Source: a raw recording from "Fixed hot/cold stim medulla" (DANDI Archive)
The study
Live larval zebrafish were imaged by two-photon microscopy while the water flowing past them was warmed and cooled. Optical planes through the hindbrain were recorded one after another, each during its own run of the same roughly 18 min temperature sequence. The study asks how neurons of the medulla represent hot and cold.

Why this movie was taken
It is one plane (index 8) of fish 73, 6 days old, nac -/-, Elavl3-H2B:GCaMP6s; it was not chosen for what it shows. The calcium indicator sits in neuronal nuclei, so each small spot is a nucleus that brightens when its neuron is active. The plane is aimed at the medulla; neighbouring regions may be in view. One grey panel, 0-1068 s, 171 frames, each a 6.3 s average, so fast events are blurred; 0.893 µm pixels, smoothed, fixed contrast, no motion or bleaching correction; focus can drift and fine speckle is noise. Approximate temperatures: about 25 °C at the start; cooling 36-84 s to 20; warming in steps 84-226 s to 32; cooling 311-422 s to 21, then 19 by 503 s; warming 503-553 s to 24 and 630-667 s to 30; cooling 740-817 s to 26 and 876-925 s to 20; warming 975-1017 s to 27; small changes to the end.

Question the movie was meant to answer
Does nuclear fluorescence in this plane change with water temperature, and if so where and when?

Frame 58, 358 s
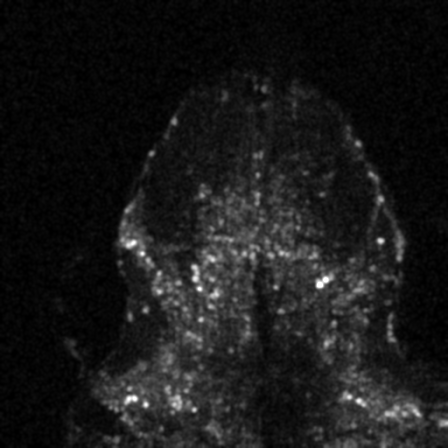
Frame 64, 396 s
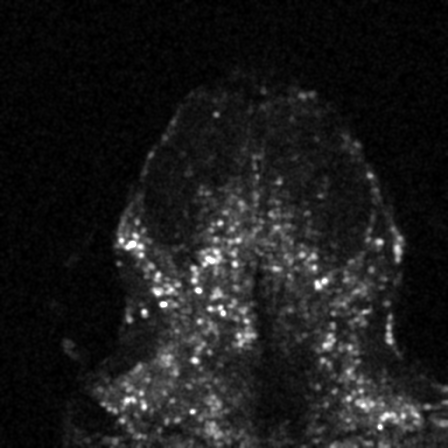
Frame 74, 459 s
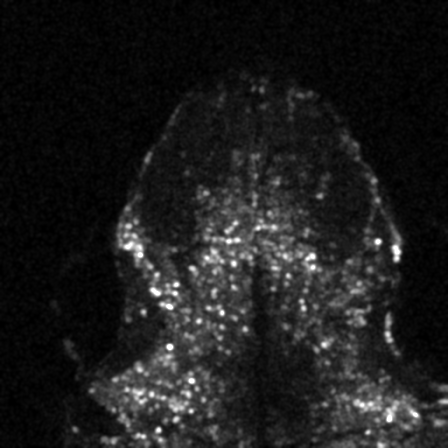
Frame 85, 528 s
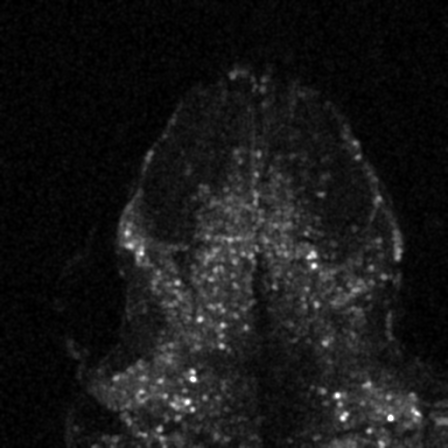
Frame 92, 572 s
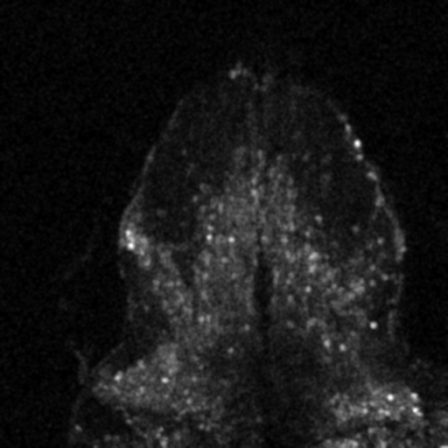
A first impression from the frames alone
Cells that fire early in cooling, go dark in slow drift and restart when cooling resumes. Seen: both groups light from about 333-339 s and again near 798 s, weaken at 842-867 s while water drifts near 25 °C, and return in place at 873 s with renewed cooling. In the close-up a nucleus at the pair's site also looks moderately bright at 57 s in the first cooling but not at 75 s. Inference: this fits cooling-rate or fast-adapting onset cells and not a report of temperature itself. Two anatomically different sites on opposite sides share one time course, which suggests a common input.

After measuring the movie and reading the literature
Four mirror-placed brain cells signal cooling, not cold
In one young zebrafish, two pairs of hindbrain nerve cells at mirror positions left and right lit up in all four large coolings and were dark when the water was warm, steadily cold, warming or drifting slowly, even at the same temperature; what makes them do so is untested.

Seen: of 199 nuclei in this plane that respond to cooling or cold, about half (102) keep more than half their response in steady cold. Four do the opposite. They lie two on each side, about 52-59 µm from the midline and mirror-placed, so the reader's 'two different sites' are one bilateral group; a third nucleus of the left column belongs to another class.

All four fire in all four large coolings. Their mean is above 30 % only at 50-82, 339-434, 792-836 and 873-942 s; single traces flicker, and one cell crosses 30 % for one frame at 31 s. None responds to a brief 1.3 °C cooling. Near 25 °C they are almost fully on in the long cooling, nearly off in the 842-867 s drift and off on the later plateau. They return in the same pixels within one 6.3 s frame, while surrounding texture shows that the plane did not change. Averaging and clipping limit timing and peak size but cannot make this pause.

What computes this is untested. Over the whole movie, cooling rate explains 62 % of the variance of their mean and temperature 7 %; a 20 s high-pass with threshold explains 72 %. But that model, fitted on the first half, predicted the second half badly (R2 0.13). So 'active while cooling, not a thermometer' is well supported, and a simple rate detector is not established.

Shared drive is inferred. Taking one side as template, the other side's two cells are the best matches of 632. The slow trend removed, they still are in 767-860 s (0.82-0.94), but less so in other coolings, where one cell ranks 82nd. Two presumed struggle events move them by at most 0.19 of maximum. Motor-like cells do rise late in two coolings, so a cold-specific motor act remains possible, as does a mechanical response to the cold line.

Elsewhere, one nucleus in another plane of this fish follows much of the pattern and one in another fish weakly; no other movie shows the four-cell group. Depths differ, so this is neither a replication nor a refutation.

Phasic cooling responses are known: mouse lamina I neurons adapt in steady cold and answer the next fall, and fly second-order neurons track rate. I found no open paper on this dataset; two zebrafish thermal papers could not be opened. What is left as possibly new is the small mirror-placed group, in one fish. The next test is temperature, flow and tail recorded together with equal cooling rates from several starts.

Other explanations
1. Swim, struggle or arousal, about 10 %. At the brain-wide events at 578 s and 220 s the cells change by -0.02 to 0.19 and -0.02 to 0.10 of maximum. The 42 cells joining both events stay near baseline at 760-860 s (46-71, base 55), but rise to about 100 late in the second and fourth coolings, so movement in cold is possible. A cold-specific motor programme is untested.
2. Mechanical response to the cold line's flow or valve, about 15 %. Silence at warming starts argues against flow change in general; no flow log, and the abrupt 873 s switch would fit.
3. Focal-plane loss at 842-867 s, under 2 %. Surrounding texture correlates 0.88-0.90 (on vs pause) and 0.93-0.96 (pause vs restart) against 0.92-0.96 within the pause. The on-vs-pause value is slightly lower; neighbours stay visible.
4. Temperature effect on indicator, under 2 %: same temperature, opposite states; rings vary little (31-58).
5. Fixed preferred temperature band, under 5 %: silent in the same band when warming, on the plateau and in slow drift.
6. Chance or spontaneous bursting, under 3 %: the strict criteria find 12 nuclei against 0.03 on average after shifting traces, though the criteria were built on these cells.
7. Display or averaging. Each frame averages 15 raw frames, so 'together' means within 6.3 s and faster order is lost; slow pauses cannot be made by this. Fixed contrast clips some peaks (3-9 frames per cell at or above 240), so peak sizes and sags are lower bounds. 1.3 px smoothing can mix R1 with R2, not left with right.

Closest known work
Nearest opened: PMC8374708 (passages), mouse lamina I projection neurons. Same: respond to innocuous cooling, adapt in stable cold, respond again to a further fall from various baselines. Differs: mouse spinal cord, ramps 0.2-2 °C/s, size set by end temperature and insensitive to rate; the passages read report no synchronous bilateral group.
PMC10624821 (opened, passages): second-order fly neurons track rate of change independent of absolute temperature; their lateral-horn targets need more than 0.2 °C/s. Differs: fly, respond to heating and cooling; here cooling only, under 0.1 °C/s.
PMC10770330 (not opened, abstract only): worm circuit for rapid-cooling avoidance.
PMC13121368 (opened, passages): zebrafish whole-brain mapping; passages found show no cooling result; cites Palieri et al. 2024 (PMC10849091, could not be opened).
Memory lead, untested: hindbrain ON, OFF and fast-adapting heat cells in larval zebrafish (Haesemeyer and colleagues); PMC6085140, tried for it, was unavailable.
Left as possibly new: a mirror-placed four-cell group in zebrafish hindbrain with this phasic pattern, seen in one fish.

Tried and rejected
Rejected: missing mirror partners and two different sites; three-cell left column as one unit; temperature alone, fixed cold threshold, focus loss.
Came out against or weak: held-out filter prediction (test R2 0.13); synchrony in the first two coolings and in uninterrupted 880-942 s cooling; R1 blip at 31 s; some clipping. My earlier ranking and first fits used a template containing L0 and the tested cells; redone without them in a check, fits dropped from 0.68 to 0.62 and from 0.78 to 0.72.
In other movies, correlations of 0.6-0.7 are mostly ordinary cold cells. In fish 90 the shifted null reached 49, so its zero means little. Restart alone is not specific: in index 2, (310,289) restarts without responding to the first two coolings.

